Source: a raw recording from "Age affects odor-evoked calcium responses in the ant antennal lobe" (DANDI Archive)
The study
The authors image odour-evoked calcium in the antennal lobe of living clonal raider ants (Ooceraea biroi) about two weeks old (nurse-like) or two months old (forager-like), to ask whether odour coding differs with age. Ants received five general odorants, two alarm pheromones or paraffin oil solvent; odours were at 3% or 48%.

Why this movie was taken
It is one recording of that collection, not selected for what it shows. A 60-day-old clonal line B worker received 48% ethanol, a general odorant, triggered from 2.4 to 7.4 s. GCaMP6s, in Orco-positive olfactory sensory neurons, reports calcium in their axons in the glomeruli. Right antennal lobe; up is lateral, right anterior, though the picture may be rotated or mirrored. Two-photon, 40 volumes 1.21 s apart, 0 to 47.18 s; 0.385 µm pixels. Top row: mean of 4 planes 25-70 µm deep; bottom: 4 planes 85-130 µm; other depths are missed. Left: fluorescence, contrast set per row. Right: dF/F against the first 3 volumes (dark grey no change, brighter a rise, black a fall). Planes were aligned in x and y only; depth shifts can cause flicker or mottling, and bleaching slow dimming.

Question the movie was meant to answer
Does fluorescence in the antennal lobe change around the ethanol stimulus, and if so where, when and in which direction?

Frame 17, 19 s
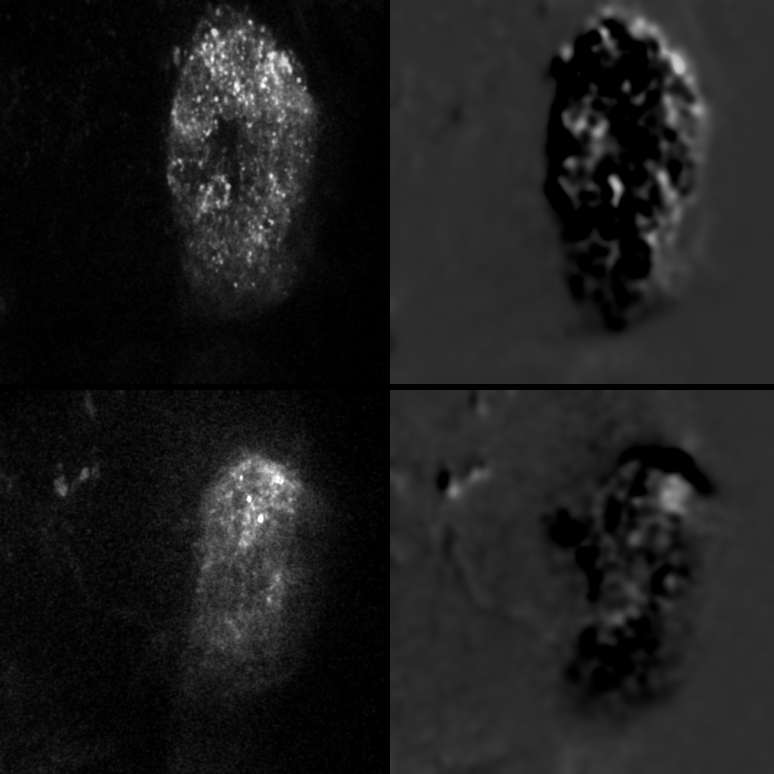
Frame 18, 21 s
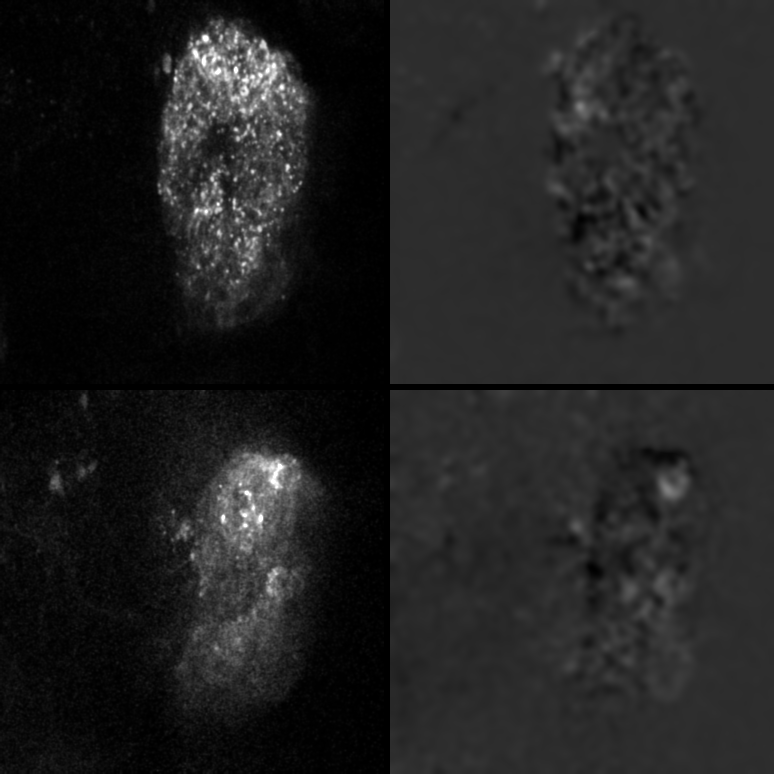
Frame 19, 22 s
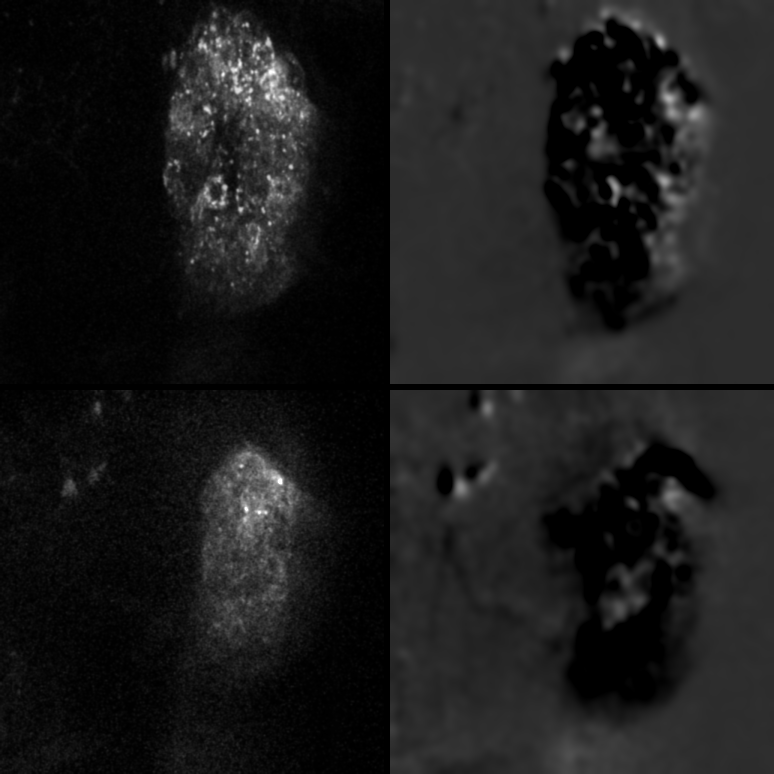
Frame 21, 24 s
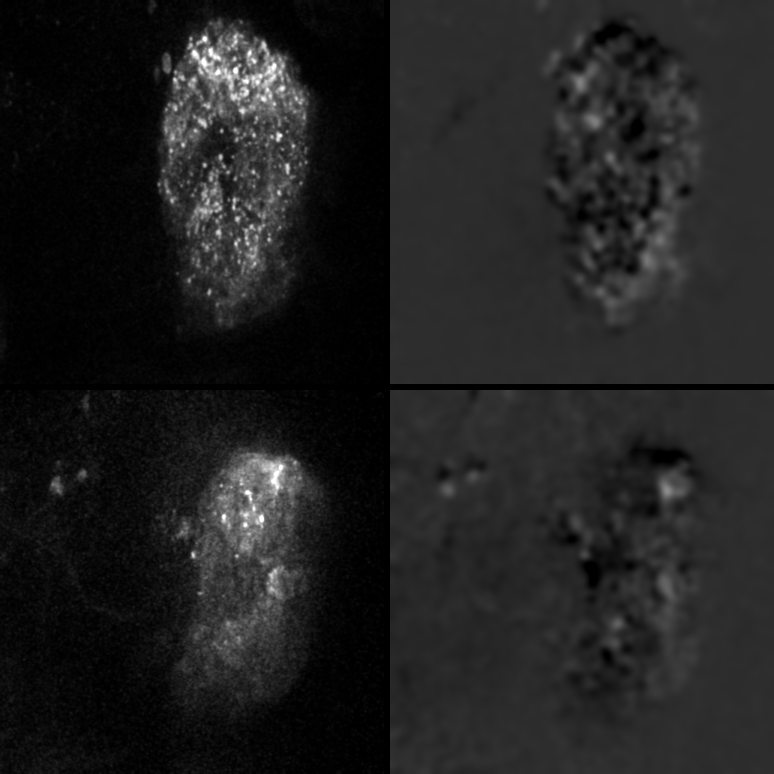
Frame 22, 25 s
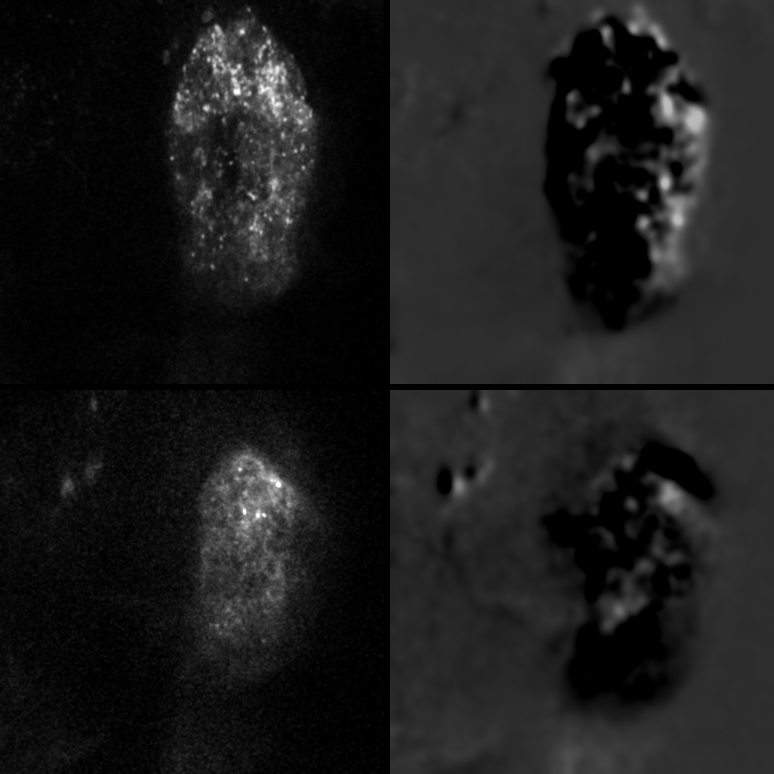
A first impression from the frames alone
The brain enters a train of nine reversible pushes that begins about 12 s after ethanol offset. Seen: from 19 s the lobe repeatedly shifts and recovers, with onsets at frames 17, 19, 22, 24, 27, 30, 33, 36 and 39, after 18 s without such events. The notes report a similar late train in this ant's second ethanol trial but not in its 3-hexanone trial. Inference: a delayed motor programme, such as swallowing, gut or head-muscle contraction or haemolymph pumping, may be switched on, possibly by ethanol. One recording cannot separate this from spontaneous activity.

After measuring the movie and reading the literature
Repeated brain jolts late in one ethanol trial
About 12 seconds after an ethanol puff ended, a glued-down ant's brain was jolted nine times and sprang back each time; this is most likely body movement of the ant, and these recordings do not show that ethanol caused it.

Two tests needed for the ethanol claim could not be run: solvent or no-odour trials, and video of the ant. What follows is therefore about movement; its cause is untested.

The jolts are real. The lobe is steady for sixteen volumes of the main movie, then is displaced and returns nine times, at exactly the frames listed by the reader. Re-aligning the images does not remove the change. The four jolts compared share one posture, and labelled clumps beside the lobe shift differently from it in eight of nine jolts. Averaging four planes and pre-aligning them may distort the size of a jolt, but would hardly make the same posture recur in both rows. Spacing is 2.4-3.6 s, and one volume per 1.21 s could hide a faster rhythm.

The link to ethanol is weak. The same ant's second ethanol trial has six clear late jolts and its 3-hexanone trial only two. That is the best evidence for a stimulus effect, but it is two trials against one. Six onset frames coincide between the ethanol trials (P about 0.01). Without a doubtful one there are five (P 0.03-0.07), and a three-frame offset matches nearly as well, so they share pacing more than a start time. Their trains start 12 and 18 s after odour-off.

Against ethanol: a jolt comes before any odour in the 3-hexanone trial and a partial one at the start of the second ethanol trial. Only one of three ethanol-treated ants shows a train; another has two jolts about 35 s after odour-off, and the third none. A young ant given a weak odour has none.

I read the jolts as spontaneous or state-dependent movement of body, mouthparts or foregut. No muscle was seen. Movement of this kind is a known nuisance: fly proboscises are glued against it, and bee imaging was skipped while sugar moved the brain. Haemolymph pumping is also possible. In the ant Methods, antennae were restrained; I read nothing about mouthparts.

Another reading is that the stimulus pauses movement. Clear jolts occupy 2 of 9 pre-odour frames and 0 of 39 afterwards (P=0.03), but including weak dips gives P=0.15, frames are not independent, and the quiet ends at a different time in each trial.

The source paper says only that a few trials were excluded for motion artefacts. What is left as new is a description of a paced late train in one ant, in two trials. The full archive, with three repeats, randomised odours and solvent controls, could settle whether it follows ethanol.

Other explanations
1. Ethanol starts a delayed motor programme (about 12%). For: trains in 2 of 2 ethanol trials of this ant, 0 of 1 with 3-hexanone. Against: a train in 1 of 3 ethanol-treated ants; late onset differs by 6 s between the two trials; jolts before odour in 2 of this ant's 3 trials. Untested: solvent trials.
2. Stimulus-evoked pause, then resumed movement (about 10%). For: clear pre-odour jolts in 2 of 9 early frames and 0 of 39 in frames 4-16 of this ant's three trials (P=0.03). Against: counting weak dips gives P=0.15; frames are not independent; the main movie has no pre-odour jolt; the quiet ends at 12, 18 and 29 s after odour-off, not at one delay.
3. Instrument or perfusion fault (about 3%). For: similar pacing in two trials. Against: lobe and outside clumps shift differently, absent from 2 of 5 movies. Perfusion was not monitored.
4. Calcium change rather than movement (under 1%). Against: outline, texture and tissue outside the lobe change together.
Mechanism inside the main explanation, not separable here: mouthparts, gut, body muscle, or haemolymph pumping (mosquito abdominal bouts run at 1.98 Hz, a check, faster than the apparent 3.6 s, though aliasing is possible).

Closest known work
Nearest opened: PMC8846588 (passages), fly proboscises were glued to minimise head motion caused by muscle contractions. Same: muscle as a motion source in brain imaging. Different: fly, no late train.
PMC6011417 (passages): honeybee calcium was not recorded in training because sugar stimulation moved the brain. Same: stimulus-linked brain movement in a restrained bee. Different: sugar, not a delayed train after an odour.
PMC11265976 (opened): same data; motion artefacts mentioned, not described.
PMC2944847 (passages): bouts of abdominal contraction and haemolymph flow in mosquitoes; no brain movement.
PMC9270438 (abstract only): odour-specific antennal movements in bees.
PMC13733831 (2,027 characters available, no match for motion, movement or muscle).
Left as new: only the description of a paced late train in one ant, two trials.

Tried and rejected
A rolling-window index failed in the main movie because the window filled with displaced frames; fixed references replaced it. My first count of weak 3-hexanone events (6, 14, 21-28) was wrong: posture matching shows a change of rest position or odour response, not jolts. The odour-response trace was usable in the main movie (peak about 0.47 at frame 8) but motion-contaminated in others. The second ethanol trial's frame 19 does not match the jolt posture in the shallow row (0.35 to jolts, 0.84 to rest) and is doubtful. Depth and lateral motion could not be separated. Literature searches found no report of a delayed train.

Could processing create it? Each row averages four planes taken at different moments of the volume, and each plane was aligned in x and y. Averaging can blur a jolt and the alignment can alter the apparent shift, so sizes are unreliable. They are unlikely to make a recurring shared posture seen in both rows. The raw planes were not available to confirm this.

